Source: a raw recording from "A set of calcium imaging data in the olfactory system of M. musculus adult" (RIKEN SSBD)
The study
In vivo two-photon GCaMP imaging at several levels of the adult mouse olfactory system (sensory neurons, their axon terminals, mitral/tufted cells), comparing activity during nasal airflow and during odors at several dilutions.

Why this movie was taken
It is one of a series of trials pairing benzaldehyde or valeraldehyde (1:100) with continuous or periodic nasal airflow; this one is benzaldehyde with continuous airflow (odor, dilution and airflow inferred from file labels). The signal is from mitral/tufted cells, inferred to be dendrites in glomeruli; GCaMP variant not recorded. Both panels show the same 509 x 24 µm strip, 0.66 µm per pixel. Top, gray: lightly smoothed fluorescence (brighter when calcium rises). Bottom: dF/F against the mean of 47-52 s, with 4 µm blur: black no change, red +30%, yellow +80%, white +150% or more, blue -25%, cyan -50%. There are 207 frames 0.106 s apart, each the mean of 3 scans, covering 47.0-68.8 s of a 76 s recording. Odor timing is not recorded; onset is put at about 54 s only by inference from sampled trials of the series. The odor may be pulsed. No motion or bleaching correction; detector offset not subtracted; no breathing trace.

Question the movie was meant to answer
Does calcium along this strip change around odor delivery under continuous airflow, and if so where, when and in which direction?

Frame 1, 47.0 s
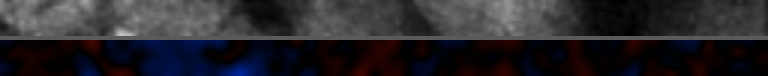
The strip most likely crosses several glomeruli, where mitral and tufted cells spread their apical dendritic tufts. Each glomerulus collects axons from sensory neurons expressing one odorant receptor; their glutamate depolarizes the tufts, and calcium enters through NMDA receptors and voltage-gated channels, which GCaMP reports. Periglomerular and short-axon cells inhibit this circuit, so from other work an odor can excite some glomeruli and suppress others. Sensory neurons can also respond to airflow pressure, so continuous flow may already be driving the tufts. The trial asks what benzaldehyde adds to, or subtracts from, that state.

Now, before the inferred odor onset, GCaMP fluorescence fills territories roughly 70 to 110 µm wide, a plausible glomerular size, separated by dim gaps that probably hold few labelled dendrites. Most territories sit close to their baseline mean, with weak patchy deviations that look like noise. One is different: in the second territory from one end, next to a wide gap, much of the neuropil lies modestly below its own mean together. Because that mean covers 47–52 s, its calcium should be higher at other moments of the baseline, suggesting fluctuating ongoing activity, perhaps spontaneous or breathing-linked, rather than odor inhibition. Slight tissue movement could also contribute.

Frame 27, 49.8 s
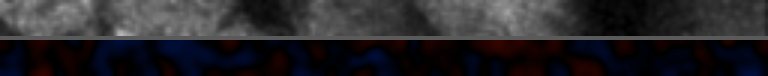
The tufts are still in their pre-odor state, with calcium hovering around baseline and no sustained rise or fall anywhere along the strip. The second territory, low at 47.0 s, is slightly above its mean by 47.4 s, slips under it at 48.0 s, is mildly up again at 48.8 s and slightly low now. This supports a fluctuation rather than inhibition, but it is not special to that glomerulus: the third territory dips at 47.4 s, and several territories are weakly raised together at 48.8 s. These swings are near the noise, so shared airflow or breathing-linked input and slight tissue movement both remain possible.

One finer change stands out. A thin process, probably a dendrite, along the third territory's border with the wide gap is faintly visible at 47.4 s, brightens at 48.0 s and is gone by 48.4 s. It may have had a brief calcium transient, or tissue movement may have carried it through focus.

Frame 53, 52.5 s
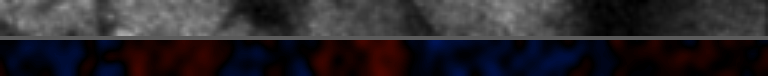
The tufts are still in ongoing, pre-odor-like activity, and the small swings now follow glomerular borders more clearly. At 52.5 s the second and third territories are each mildly raised across most of their neuropil, while the first and fourth are mostly slightly low. Tufts in one glomerulus share sensory input and, from other work, are coupled by gap junctions and glutamate spillover, so they would be expected to drift together and separately from their neighbours. Opposite signs side by side fit poorly with one airflow or breathing signal driving all glomeruli in step, although differing phases or uneven tissue movement could still produce them.

Most swings reverse within about half a second: the fourth territory is low at 50.2 s, near baseline at 50.7 s and low again at 51.1 s. The third is the mild exception, slightly raised from 51.6 s onward. That rise remains well under 30%, too weak to call an odor response; whether it grows or fades will tell.

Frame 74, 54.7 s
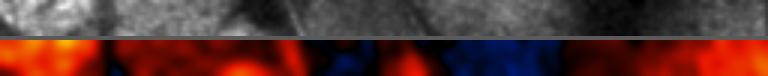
Several glomeruli have just been recruited, and not quite together. Mitral/tufted calcium was near baseline everywhere at 54.4 s; by 54.6 s it had jumped 25–30% in the dim far-end territory and just over 20% in the first, while the second had not moved. By 54.7 s the first is about 40% up, with spots near 65%, and the far end about 30%. The second is only starting, at roughly 13%, except for a patch beside the wide gap already near 50%. Sensory-axon glutamate driven by benzaldehyde is the likely cause, although the inferred odor onset itself rests on signals like these. Territory borders stay in place, so tissue movement is a poor explanation.

The third territory's neuropil stays near baseline, its earlier slight rise having faded by 53.2 s, so that was no precursor. Yet the thin process on its gap-side border brightens again, and a focal rise appears on its other border. These may be dendrites of cells driven by other glomeruli, passing between tufts. The fourth territory is about 5% low, but it was already 2–3% low before onset; odor-evoked inhibition is not yet shown.

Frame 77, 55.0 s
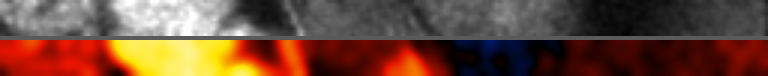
The glomeruli are responding in sequence rather than together. Mitral/tufted calcium in the second territory climbs from about 13% above baseline to roughly 100% within 0.3 s, most steeply between 54.8 and 54.9 s. Its weak response at 54.7 s was therefore the start of a later, larger one. The patch beside the gap led and the rest of the tuft then caught up, suggesting that dendrites of one cell, or a separate small glomerulus there, fired first.

Meanwhile the first territory, after peaking near 40% at 54.8 s, falls to about 27%, and the far-end territory from about 30% to 12%. Their input was probably brief, perhaps limited to one breath or odor pulse. Lateral inhibition recruited by the second glomerulus could also have cut it short, but neither cause is shown. Opposite changes within fixed borders argue against movement.

Calcium keeps rising in both border structures of the third territory, whose neuropil reaches about 10% above baseline. The fourth climbs back from about 5% low to baseline, so there is no inhibition here; a weak, late excitation is as likely.

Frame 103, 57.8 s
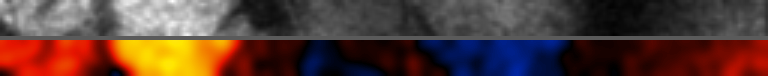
The odor-period response has become a train of pulses, timed differently in each glomerulus. Mitral/tufted calcium in the first territory peaks at 34–39% every 0.6 s (55.5, 56.1, 56.6 and 57.3 s) and falls to about 10% between. The far end reaches 15–18% about 0.1 s earlier each time, and the third reaches 22–28% about 0.2 s later, returning to baseline in between. The first pulse was thus one of a series. No such rhythm showed before onset, so pulsed odor is a likelier pacemaker than breathing or airflow alone, though neither was recorded.

The second territory pulses on top of a plateau. Its peaks fall from about 100% to 77% and its troughs to 57% by 56.6 s, then both recover by roughly 5–15 points. Slow GCaMP decay alone cannot explain that; drive must continue. The patch beside the gap instead fell to 10–20% by 55.8 s, so it is a separate small unit.

The fourth, about 5% up at 55.2 s, sinks unevenly to 8–10% below baseline. Local inhibition could do this, but in other work suppressed mitral/tufted calcium nearly always came with reduced glutamate input (PMC8059884).

The process beside the gap fades within about a second, while the structure on the third's other border keeps pulsing with it.

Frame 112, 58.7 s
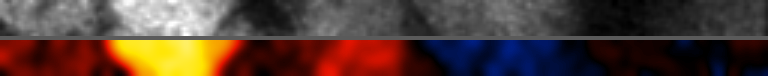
The glomeruli keep firing in a fixed order within each 0.6 s cycle. Mitral/tufted calcium peaks first at the far end (about 15% at 57.8 and 58.3 s), then 0.1 s later in the first territory (39% at 57.9 s, 32% at 58.5 s), and about 0.2 s after that in the third (26% at 58.1 s, 28% at 58.6 s), which returns to baseline between. The second moves with the third, between roughly 70% and 85%. The third therefore follows the first by about a third of a cycle: this is a sequence rather than simple opposition. Glomeruli tuned to the same pulses could fire at different phases through differing input latency or local inhibition; in other work glutamate onset itself varies between glomeruli (PMC8059884).

The first territory and far end also led the second and third at onset, so that sequence was probably this same phase order. Breathing could pace it, but the absence of any such rhythm before onset favours odor pulses.

The fourth stays about 5–10% low with a weak rhythm of its own, least low about 0.1 s after the third's peak. That suggests a sustained fall carrying a small late modulation. Fixed borders argue against movement as the cause.

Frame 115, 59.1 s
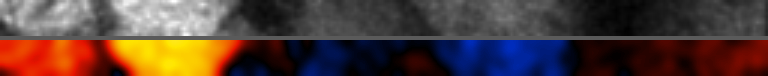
The glomeruli have gone through another turn of the cycle. Mitral/tufted calcium in the third territory falls from 25–30% above baseline to about 10% at 58.9 s, to baseline at 59.0 s and slightly below it at 59.1 s. The first territory climbs over the same interval from about 12% to 35%, mostly after 58.9 s, while the far end rises to roughly 15% at 59.0 s and then eases. The first territory's highs at 57.9, 58.5 and now 59.1 s keep the 0.6 s spacing, as steady as expected from an external pacemaker such as pulsed odor.

The third's fall suggests its excitation ends each cycle, perhaps helped by periglomerular inhibition, though its slight undershoot is near noise. The second eases only from about 85% to 75%, probably because input persists or GCaMP decay bridges the cycles.

The fourth stays suppressed and deepens slightly, from about 7% to 11% below baseline. It did the same one cycle earlier, so a weak rhythm on top of a steady fall is likely, although the change is small.

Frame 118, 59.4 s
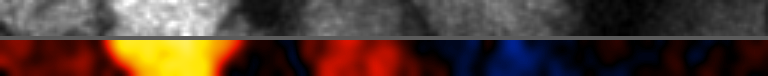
The third territory's tufts fire another cycle: mitral/tufted calcium jumps from just under baseline at 59.1 s to about 16% at 59.2 s and 30% at 59.3 s, then drops back to about 20% by 59.4 s. This rise takes only about 0.2 s and spans the whole tuft, as expected from a synchronized volley of sensory glutamate. The peak comes roughly 0.6 s after the last one, so the pacemaker is holding. The second territory climbs with it, from about 75% to 85–90%, while the first falls from 35% to about 12% and the far end returns close to baseline, keeping the phase order.

The fourth territory's suppression now lifts, from about 11% below baseline to roughly 5%, with a central patch staying lowest. This supports a weak rhythm there. Because it recovers while the second and third rise, immediate lateral inhibition from those two is a poor explanation; delayed inhibition, rhythmically reduced sensory drive or a weak excitation of its own that arrives late remains possible.

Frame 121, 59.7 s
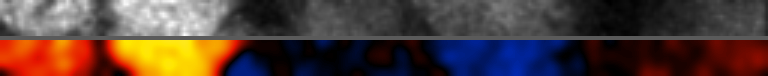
The rhythm swings back to its other phase, and the far-end tufts lead. Mitral/tufted calcium there rises from baseline to about 12% by 59.5 s and 15% by 59.6 s. The first territory, still near 12% at 59.5 s, climbs to 25% at 59.6 s and 37% at 59.7 s, as the far end begins to ease. The far end also peaked first in the earlier cycles, so these two probably have slightly different input latencies.

The third territory drops from about 30% at 59.3 s through 19% and 7% to baseline at 59.6 s. Losing 10–12 points per 0.1 s, it could be following calcium clearance and fast GCaMP decay after a brief volley, so no focus shift is needed. The second eases only to about 75%.

The fourth sinks again, to about 11% below baseline across most of its tuft, strengthening the case for a rhythm in its suppression. Its fall accompanies the rise in the first and far end, so inhibition timed by those or unseen glomeruli is possible, as is reduced sensory drive.

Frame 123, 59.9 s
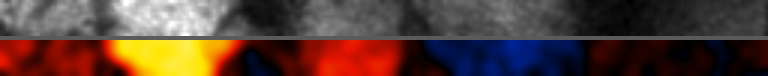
The third territory's tufts fire their next cycle on schedule. Mitral/tufted calcium jumps from baseline to about 20–25% within one 0.1 s step, then reaches roughly 27% at 59.9 s, about 0.6 s after the last peak. The peak is within the range of earlier ones, so the drive shows no clear adaptation yet. Such an abrupt rise, filling the tuft between unchanged borders, fits a synchronized sensory volley shared by its sister cells, perhaps boosted by gap junctions and glutamate spillover. The second territory gains about 10 points, from 75% to 85–90%, so its rhythm still rides on a large sustained response.

The first territory falls in two steps to about 16%, and the far end returns close to baseline, preserving the phase order.

The fourth recovers more slowly, from about 11% to 8% below baseline, and again does so as the second and third rise. That repeat supports rhythmic modulation of its suppression, though the change remains small.

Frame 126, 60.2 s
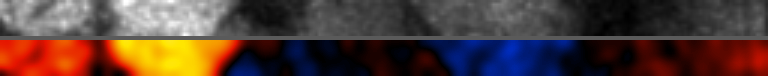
The glomeruli swing back to the other phase, and again the far-end tufts lead. Mitral/tufted calcium there reaches about 13% by 60.1 s, while the first territory is still near 14% and only jumps to about 33% at 60.2 s. This repeated lag of about 0.1 s supports a fixed difference in sensory latency or local inhibition between the two.

The third territory's calcium falls from about 27% to 14%, then 5%, then baseline. As in the previous cycle, a decline that roughly halves each 0.1 s could be calcium clearance and fast GCaMP decay after a brief volley. The second eases to about 75%, close to its recent troughs, so it shows no adaptation.

The fourth is sinking again and reaches about 10% below baseline. Across the recent cycles its lows coincide with the first territory's peaks. That timing leaves inhibition linked to the first, inhibition from unseen glomeruli and reduced sensory drive all possible.

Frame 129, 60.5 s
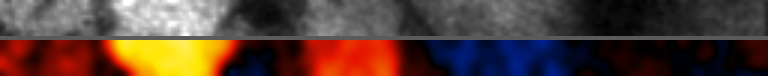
The third territory's tufts fire again on schedule, with no loss of strength. Their mitral/tufted calcium edges above baseline at 60.3 s, jumps to about 32% at 60.4 s and holds there at 60.5 s, about 0.6 s after the last peak. Most of the rise takes one 0.1 s step across the whole tuft, again fitting a synchronized sensory volley. Calcium usually falls back by the second frame of a cycle, so the hold suggests this volley is lasting longer.

The first territory holds near 35% at 60.3 s, then drops to about 23% and 15%. The far end is already falling at 60.3 s and returns close to baseline. It therefore leads on the way down as well as up, as expected if its whole input cycle arrives about 0.1 s earlier.

The second recovers to about 85%, as in the cycles since 58 s, so its drive is not adapting.

The fourth stays about 11% low through 60.4 s, easing to about 8% only after the third has risen. This repeated late recovery still argues against immediate inhibition by the third.

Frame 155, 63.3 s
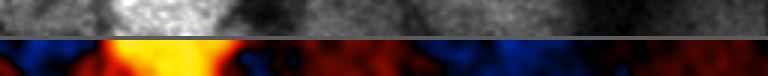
The glomeruli drop out of their rhythm into a steadier state. The third territory's last volley is its largest: mitral/tufted calcium reaches nearly 40% at 60.7 s and fades over about 0.3 s to 15%. The first territory has no next peak near 60.9 s; it falls to baseline by 61.0 s, then averages about 5% low, with patches 10% low. Its last peak, at 60.3 s, was the tenth since onset, spanning nearly 6 s. Odor delivery or its pulsing probably stopped then, and the third's prolonged volley may follow from the missing next pulse. A change in breathing is less likely, because no rhythm preceded the odor period.

The third stays near 15–20% until 63 s, then eases to about 10%. The second remains about 80% up without pulsing. Nearly 3 s without decay implies continuing drive, perhaps from lingering odor or persistent sensory firing, rather than slow GCaMP decay.

The fourth stays roughly 8–10% low, so its suppression outlasts the rhythm. The first's new deficit could be post-excitatory inhibition or reduced sensory drive, and a tissue shift of about 1 µm may deepen some patches. The far end drifts up to 5–10% from 61.9 s.

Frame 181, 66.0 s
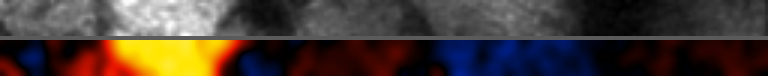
The glomeruli stay in the steadier state, but their after-effects now part ways. Mitral/tufted calcium in the first territory, about 5% low at 63.3 s, recovers to baseline or just above over most of the tuft by 66.0 s, leaving one low patch. A deficit that fades over several seconds fits post-excitatory inhibition wearing off, or sensory drive returning. In mouse glomeruli, activity after odor offset has been found inverted relative to the odor response (PMC13066794). The fourth shows no such recovery: it stays about 8–10% low, so its suppression probably has a separate, continuing cause, though slow drift remains possible.

The second territory holds at about 80%, still pointing to persistent drive. The third eases from about 10–13% to 5–10%, and the far end also weakens slightly at the end; neither shows swings of the earlier size.

At the first territory's edge nearest the second, a small ring-shaped profile is probably a tufted cell body with GCaMP excluded from its nucleus. Its rim and surroundings climb from about 12% to 18% alongside the first territory's recovery, while the second stays flat. The cell therefore more likely belongs to the first glomerulus, and light spreading from the second is a poor explanation.

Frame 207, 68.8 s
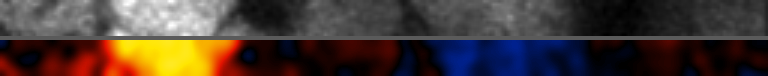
The glomeruli hold their steadier state to the end, with no return of the rhythm. Mitral/tufted calcium in the second territory stays near 80% above baseline, more than 8 s after the last clear cycle. That persistence fits continuing drive, from lingering odor or persistent sensory firing, though a lasting focus shift could contribute.

The first territory completes its recovery: its low patch shrinks after 67.0 s, and most of the tuft ends 5–10% above baseline, so its post-rhythm deficit was transient. The third stays only about 5% up, and the far end wavers weakly just above baseline.

The fourth remains about 10% low; its deeper dip at 66.5 s is no larger than flicker. Because the first has recovered, uniform bleaching cannot explain this deficit. Lasting inhibition or reduced sensory drive fits, but local drift remains possible, especially as this territory was already slightly low before onset.

Overall, calcium changed glomerulus by glomerulus in both directions, but benzaldehyde's role in this trial alone rests on inferred timing.

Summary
Mitral and tufted cells spread dendritic tufts in glomeruli, where sensory axons excite them and local interneurons can inhibit them; GCaMP reports the resulting calcium. Along this strip, territories that are probably glomeruli showed only weak, partly independent fluctuations from 47.0 to 54.4 s. At 54.6–54.7 s the first territory and the far end rose, and the second followed, reaching about 100% above baseline by 55.0 s. All then pulsed every 0.6 s, about ten times in 6 s, in a fixed order: far end, first about 0.1 s later, third and second about 0.2 s after that. The second pulsed on a high plateau and stayed near 80% to the end. The fourth sank unevenly to about 10% below baseline by 57.4–57.8 s and stayed low, with a weak rhythm. After a last, largest peak in the third at 60.7 s the rhythm stopped. The first dipped about 5% and recovered by 68.8 s, while the third relaxed slowly. Pulsed odor probably set the pace; sensory drive and local inhibition probably shaped the differences, but none was measured.

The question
The movie answers this largely. Calcium changes glomerulus by glomerulus and in both directions. The quiet baseline (47.0 s) against 54.7 and 55.0 s shows the excitation; 59.4 and 60.2 s show different phases of the rhythm; 63.3 and 68.8 s show what persists. Increases in the first, second and third territories and the far end are convincing, and a repeat benzaldehyde trial gave the same order and timing. In two valeraldehyde trials the first territory did not respond and the fourth was excited, so the pattern depends on the odor. The fourth's decrease is small but recurs in the repeat; it was already 2–3% low before onset, so drift may contribute. Under continuous airflow the baseline has no rhythm, whereas trials with periodic airflow pulse every 0.6 s before odor as well. The rhythm here is therefore tied to the odor period. Without odor and breathing traces or a no-odor control, exact odor timing and what airflow itself contributes remain unknown.

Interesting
1. Glomeruli fire in sequence within each cycle (59.4 versus 60.2 s), the third about a third of a cycle after the first, and the far end about 0.1 s ahead of it. The repeat trial shows the same lags and nearly the same clock times, which fits an odor pulse locked to the trial better than breathing. Different glutamate latencies, seen between glomeruli in other work (PMC8059884), or local inhibition could set the order. I am fairly sure of the order. Test: faster imaging with breathing and odor traces, then with interneurons silenced.

2. The second territory stays about 80% raised for 8 s after the rhythm ends, while others relax. All benzaldehyde trials examined show this, whereas after valeraldehyde its smaller rise fades within about 3–5 s. A focus shift is therefore unlikely to be the main cause; lingering benzaldehyde, persistent sensory firing or recurrent excitation could sustain it. Test: record odor concentration and image sensory terminals alongside.

3. The fourth stays low while the first's late deficit recovers, suggesting two kinds of suppression. In other work suppressed mitral/tufted calcium nearly always came with less glutamate (PMC8059884), so lost sensory drive may explain the fourth at least as well as inhibition; the first's dip resembles the inverted activity seen after odor offset (PMC13066794). The repeat trial shows both, but a late tissue shift of about 1 µm keeps my confidence moderate. Test: blank-air trials with drift correction, image glutamate, then block GABA receptors.

